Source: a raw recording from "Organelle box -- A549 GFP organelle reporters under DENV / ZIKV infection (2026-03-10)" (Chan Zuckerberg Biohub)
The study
Live A549 human lung adenocarcinoma cells, each well carrying one GFP-tagged organelle marker, are imaged in 3D every 6 h on a spinning-disk confocal, in dengue-infected, Zika-infected and two uninfected wells.

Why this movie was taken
It is one field of many (16 dengue, 16 Zika, 31 uninfected with this marker), collected to follow organelles and cell state during infection; it was not chosen for an event. This is dengue well C2. Left: GFP-tagged H2BC21, marking chromatin, as a maximum projection that may not span the full cell depth (gamma 0.7; brightest parts can saturate). Right: label-free phase of the same field, one plane. Scale 0.353 µm per pixel. Four frames, at 0, 6, 12 and 18 h after the first frame; filming began a few hours after virus was added, exact delay and dose not given. No channel reports which cells are infected. Cells can move, divide or detach unseen between frames. Bleaching, drift and focus are uncorrected. Fields of one well may overlap and are not independent replicates.

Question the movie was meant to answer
Do the number, arrangement, shape or chromatin appearance of the nuclei, and the cells' look in phase, change over 18 h in the dengue well, and does any change differ from uninfected or Zika wells?

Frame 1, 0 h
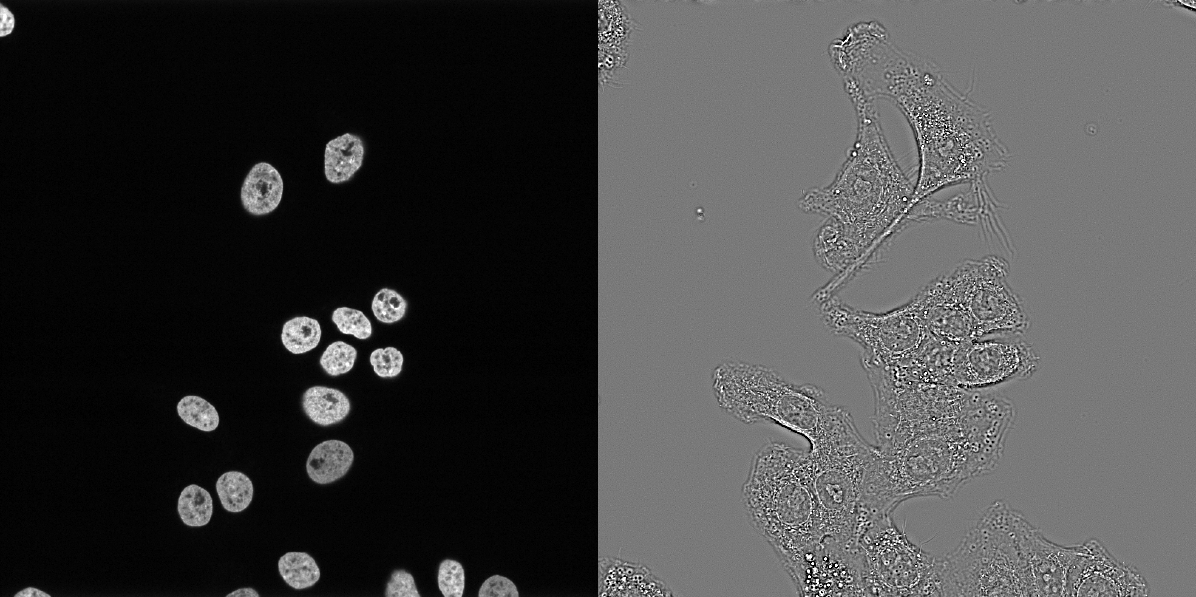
These A549 lung carcinoma cells carry GFP on H2BC21, a core histone built into nucleosomes, so the signal maps how DNA is packed: denser chromatin is brighter, and nucleoli, which hold little DNA, appear as dark holes. Dengue is an RNA virus that copies its genome on remodelled ER membranes in the cytoplasm, so the nucleus reports infection mostly indirectly, through cell-cycle change, stress or death. In other work, however, dengue capsid and NS5 proteins also enter nuclei, and capsid binds histones. The movie asks whether any of this alters nuclei or cell shape over 18 h.

A few hours after virus was added, the population looks healthy. Every clearly visible nucleus is in interphase, with smooth, mostly oval outlines, fine-textured chromatin and nucleolar holes; none shows condensed mitotic chromosomes or the shrunken, fragmented chromatin of apoptosis. One nucleus in the crowded group of five is notched, and sizes and brightness vary, probably reflecting cell-cycle stage, ploidy and reporter level. In phase, cells lie flat in loose islands with much free substrate, and the upper ones trail thin fibres and a long process, suggesting adhesion and migration. Nothing here identifies which cells, if any, are infected.

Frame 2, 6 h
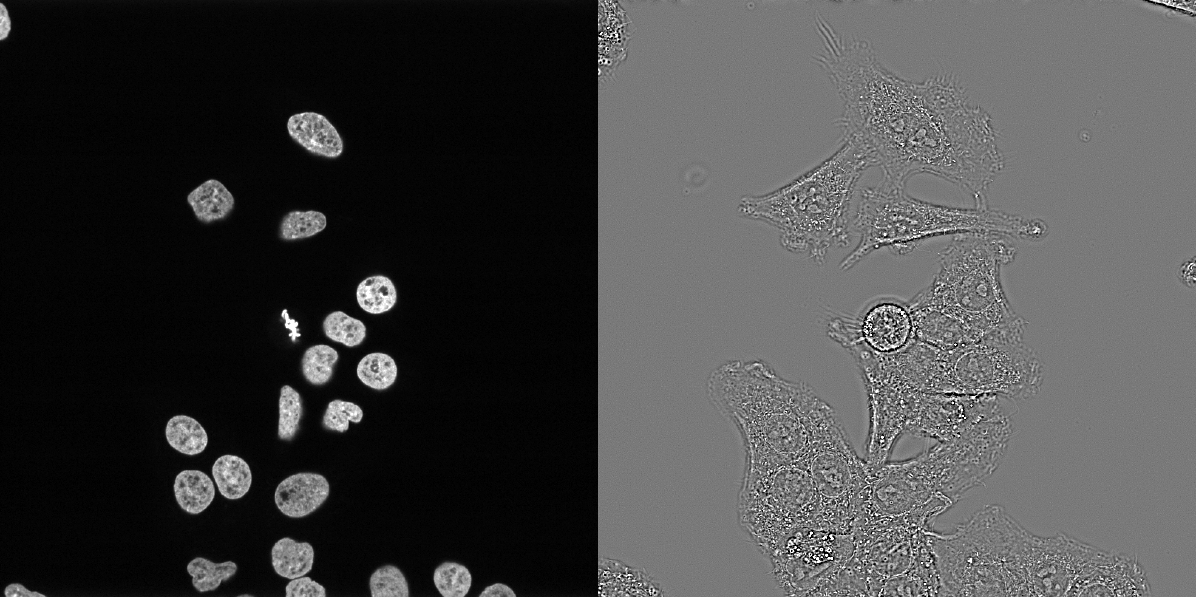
At least one cell is now dividing, so the cell cycle is still running here. Its chromatin has condensed into a compact, very bright, ragged bar with protruding chromosome arms, and phase shows the same cell rounded up, as spindle assembly requires. This is probably late prometaphase or metaphase seen edge-on. Its position suggests it was the leftmost nucleus of the crowded five.

Others are growing toward division: the three nuclei of the lower-left island have enlarged from about 165 to 190 µm² on average and the two at the right of the crowded group from about 133 to 176 µm², with more total histone signal, as expected if they are copying DNA. Two divisions probably finished unseen: the upper group now has three nuclei instead of two, in three separate cells, and a pair of nuclei lies where one large nucleus sat below the five. Migration could contribute.

The upper cells have rearranged, and their nuclei are more elongated or angular, probably reflecting spreading and cytoskeletal tension. One nucleus of the lower pair is deeply cleft. Another, near the lower edge, is lobed and lies against a dense pack of vesicles in its own cell, already there at 0 h, which may be pressing into it; in liver cells, packed lipid droplets can indent nuclei this way [PMC10120019]. Uninfected wells show lobed and notched nuclei at least as often at this hour, so these shapes need no virus. No nucleus shows apoptotic fragmentation.

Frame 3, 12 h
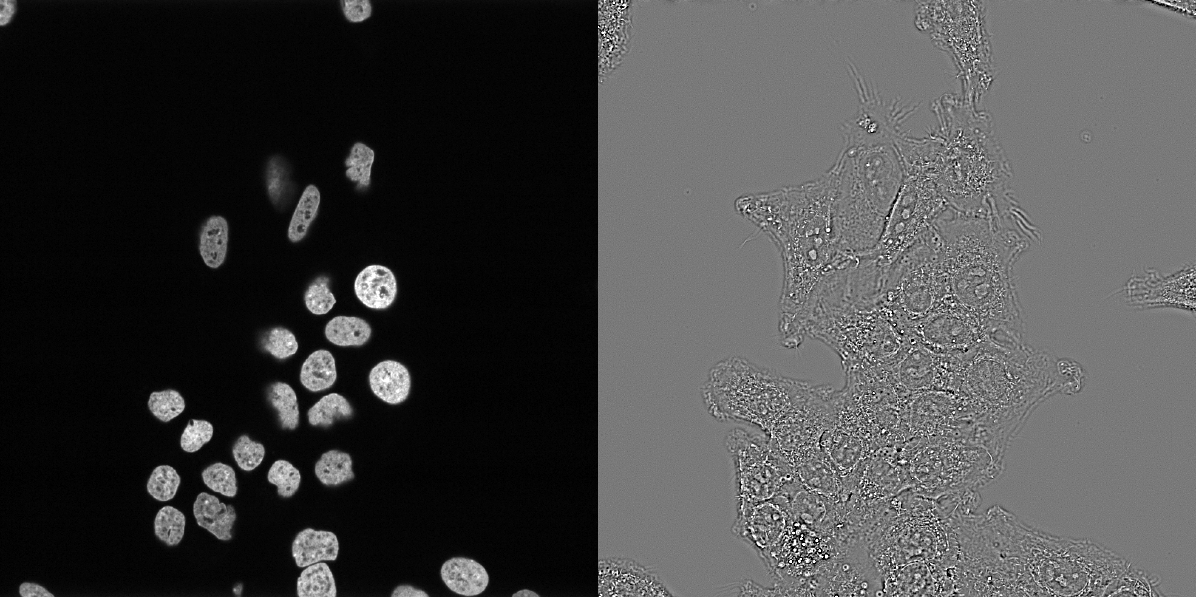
The population has gone through a burst of division, so these cells have not stopped cycling. The mitotic cell seen at 6 h has no rounded form left, and two small interphase nuclei flank its former position, so it probably completed mitosis and its daughters respread. In the lower-left island, six smaller nuclei (about 127 µm² each) lie where three large ones (about 190 µm²) were, and two smaller nuclei replace the large one beside them. This fits about four unseen divisions, each sharing a duplicated genome between two daughters, though migration could have shuffled cells. The upper group has also gone from three cells to four, probably by division of its large topmost cell, while one cell enters the field above it and another reaches in from the side. The two bright round nuclei at the right of the central group have not divided and keep enlarging, to about 216 µm².

The cells also close gaps: the lower-left and central islands now form a more continuous sheet. Crowding may dent some nuclei, but several dents are not real edges. The chromatin signal fades out gradually there, and one upper nucleus that is whole in phase, nucleoli included, is almost dark in the histone signal, so parts lie outside the captured depth. The notch now seen in the formerly cleft nucleus has such a faded edge and cannot be counted as persisting. The lobed nucleus probably persists, still beside the vesicle pack. No nucleus is clearly apoptotic, and dented or blurred nuclei are just as common in uninfected wells.

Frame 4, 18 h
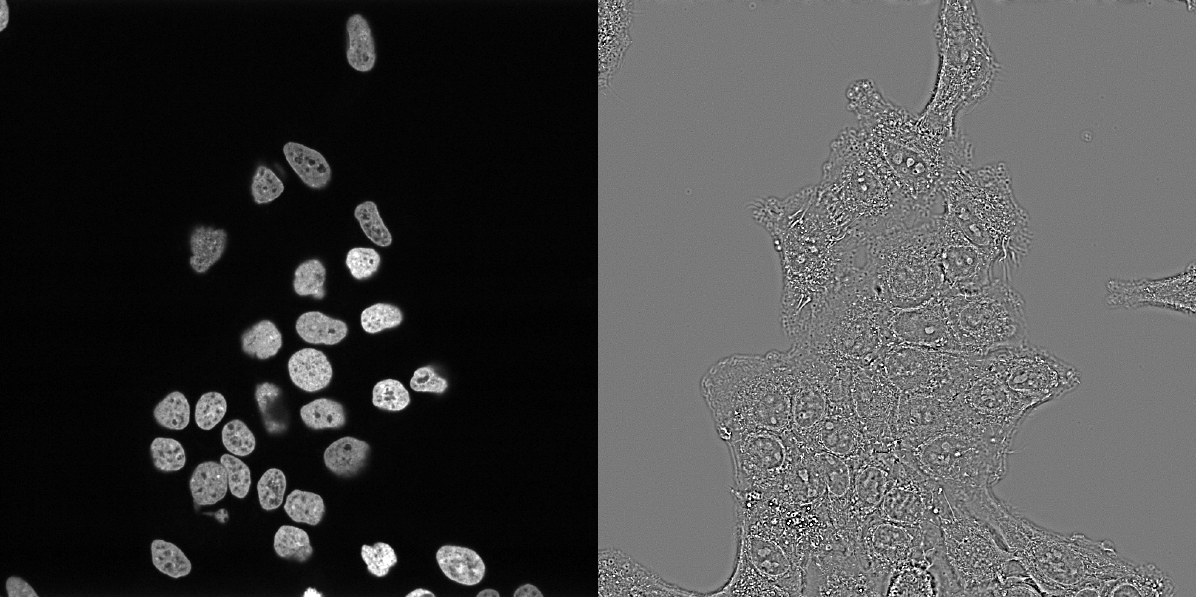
The cells are still cycling: each of the two brightest large round nuclei right of the central group has probably divided, because two smaller nuclei (about 137 µm² each, from about 216) of similar brightness now lie near each former position. At the lower edge, very bright chromatin under a rounded cell is probably another mitosis, cut off by the field boundary. Near it, where no nucleus lay at 12 h, sits a compact, very bright nucleus without clear nucleoli, perhaps entering or just leaving mitosis.

The lobed nucleus has become round, but a chromatin body about 5 µm wide lies beside it, at the edge of the vesicle pack. Its faint, thin tail points back to a small peak on the nucleus, so it probably budded off, or is still tethered. Pressure or traction on a weak nuclear envelope, or a chromosome trapped at an earlier division, could do this. A small chromatin body also sits against a nucleus in an uninfected well, so infection is not needed to explain it.

Many of the small daughter nuclei have rounder outlines, which fits re-expansion after mitosis. Other dents seem to have smoothed, but changing captured depth may explain some of that, so squeezing and release is only a guess. The large void in one central nucleus is probably also depth: its edge fades gradually and a dim signal remains inside.

Cells have filled the notch between islands, making the sheet more continuous. There is no widespread rounding, detachment or apoptotic fragmentation, so any infection here has not visibly stopped growth by 18 h.

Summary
H2BC21 is a core histone, so its GFP signal shows how these A549 cells package and share out their DNA, while phase shows how they spread and adhere. At 0 h, all clearly visible nuclei were in interphase and the cells formed loose islands. At 6 h, one rounded cell carried condensed chromosomes, direct evidence of mitosis, and many interphase nuclei had enlarged. By 12 h that rounded form was gone and two small interphase nuclei flanked its place, so it had probably divided. The lower-left island and the upper group had gained nuclei, best explained by unseen divisions. By 18 h, two large, bright nuclei had apparently each been replaced by a pair, and another mitosis was probably under way at the lower edge. Visible nuclei, including partial ones, rose from about 19 to about 34, with some entry from outside. As numbers grew, the cells respread and filled gaps, covering about 33% of the field at first and 42% at the end. Many nuclei changed outline, but interphase texture and nucleoli persisted.

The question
Within this field, nuclear number clearly rises across all four frames, and nuclei become more crowded. Shapes become more varied: cleft and lobed nuclei at 6 h, many irregular ones at 12 h, and a small chromatin body at 18 h. Some later dents, and the void in one nucleus at 18 h, are probably parts outside the captured depth. Chromatin shows mitotic condensation (clear at 6 h, probable at 18 h) but no sustained population-wide change and no clear apoptosis. In phase, gaps close without widespread rounding or loss.

The comparison is answered only roughly, from three uninfected fields and one Zika field. Uninfected cells also divide, fill gaps and have irregular nuclei: about 32% of whole nuclei at 0 h and 47% at 18 h, against none of 13 and about 32% (9 of 28) here. Nuclear counts rose about 1.2- to 1.6-fold in uninfected fields, 1.9-fold in the Zika field and 1.8-fold here. One uninfected field even holds a blebbing, dying cell at 6 h. The Zika field has dim, crumpled nuclei not seen here, but one field cannot tie them to the virus. Thus nothing in this field stands out as a dengue effect. Infected cells are unmarked, fields are few and focus varies, so an effect in some cells is not excluded.

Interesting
First, two nuclei at the right of the central group probably enlarge from 0 to 12 h, from about 133 to 216 µm², while their total histone signal about doubles; each then gives way to two smaller ones by 18 h. This fits growth through S/G2 followed by division; confidence is moderate because identities are inferred and signal depends on captured depth. Imaging every 10 minutes with a FUCCI cell-cycle reporter, then staining for dengue NS3, would show whether infected cells do this.

Second, the vesicle-packed cell probably holds the lobed nucleus and later a tailed chromatin fragment, always beside the vesicles. Pressure from the vesicles, a missegregated chromosome or a torn nuclear bud are possible; confidence is low to moderate, and a small chromatin body beside a nucleus in an uninfected field shows that infection is not required. Lipid-droplet or lysosome dye, lamin, centromere, cGAS and viral staining, with full-depth stacks, could separate them.

Third, small daughter nuclei at 12 h are often scalloped and rounder by 18 h. Re-expansion after mitosis is plausible, as is squeezing by neighbours followed by release, but lost depth mimics dents, so confidence is low. Full-depth stacks with a lamin marker every 30 minutes, in infected and uninfected wells, with and without relaxing actomyosin, would test it.

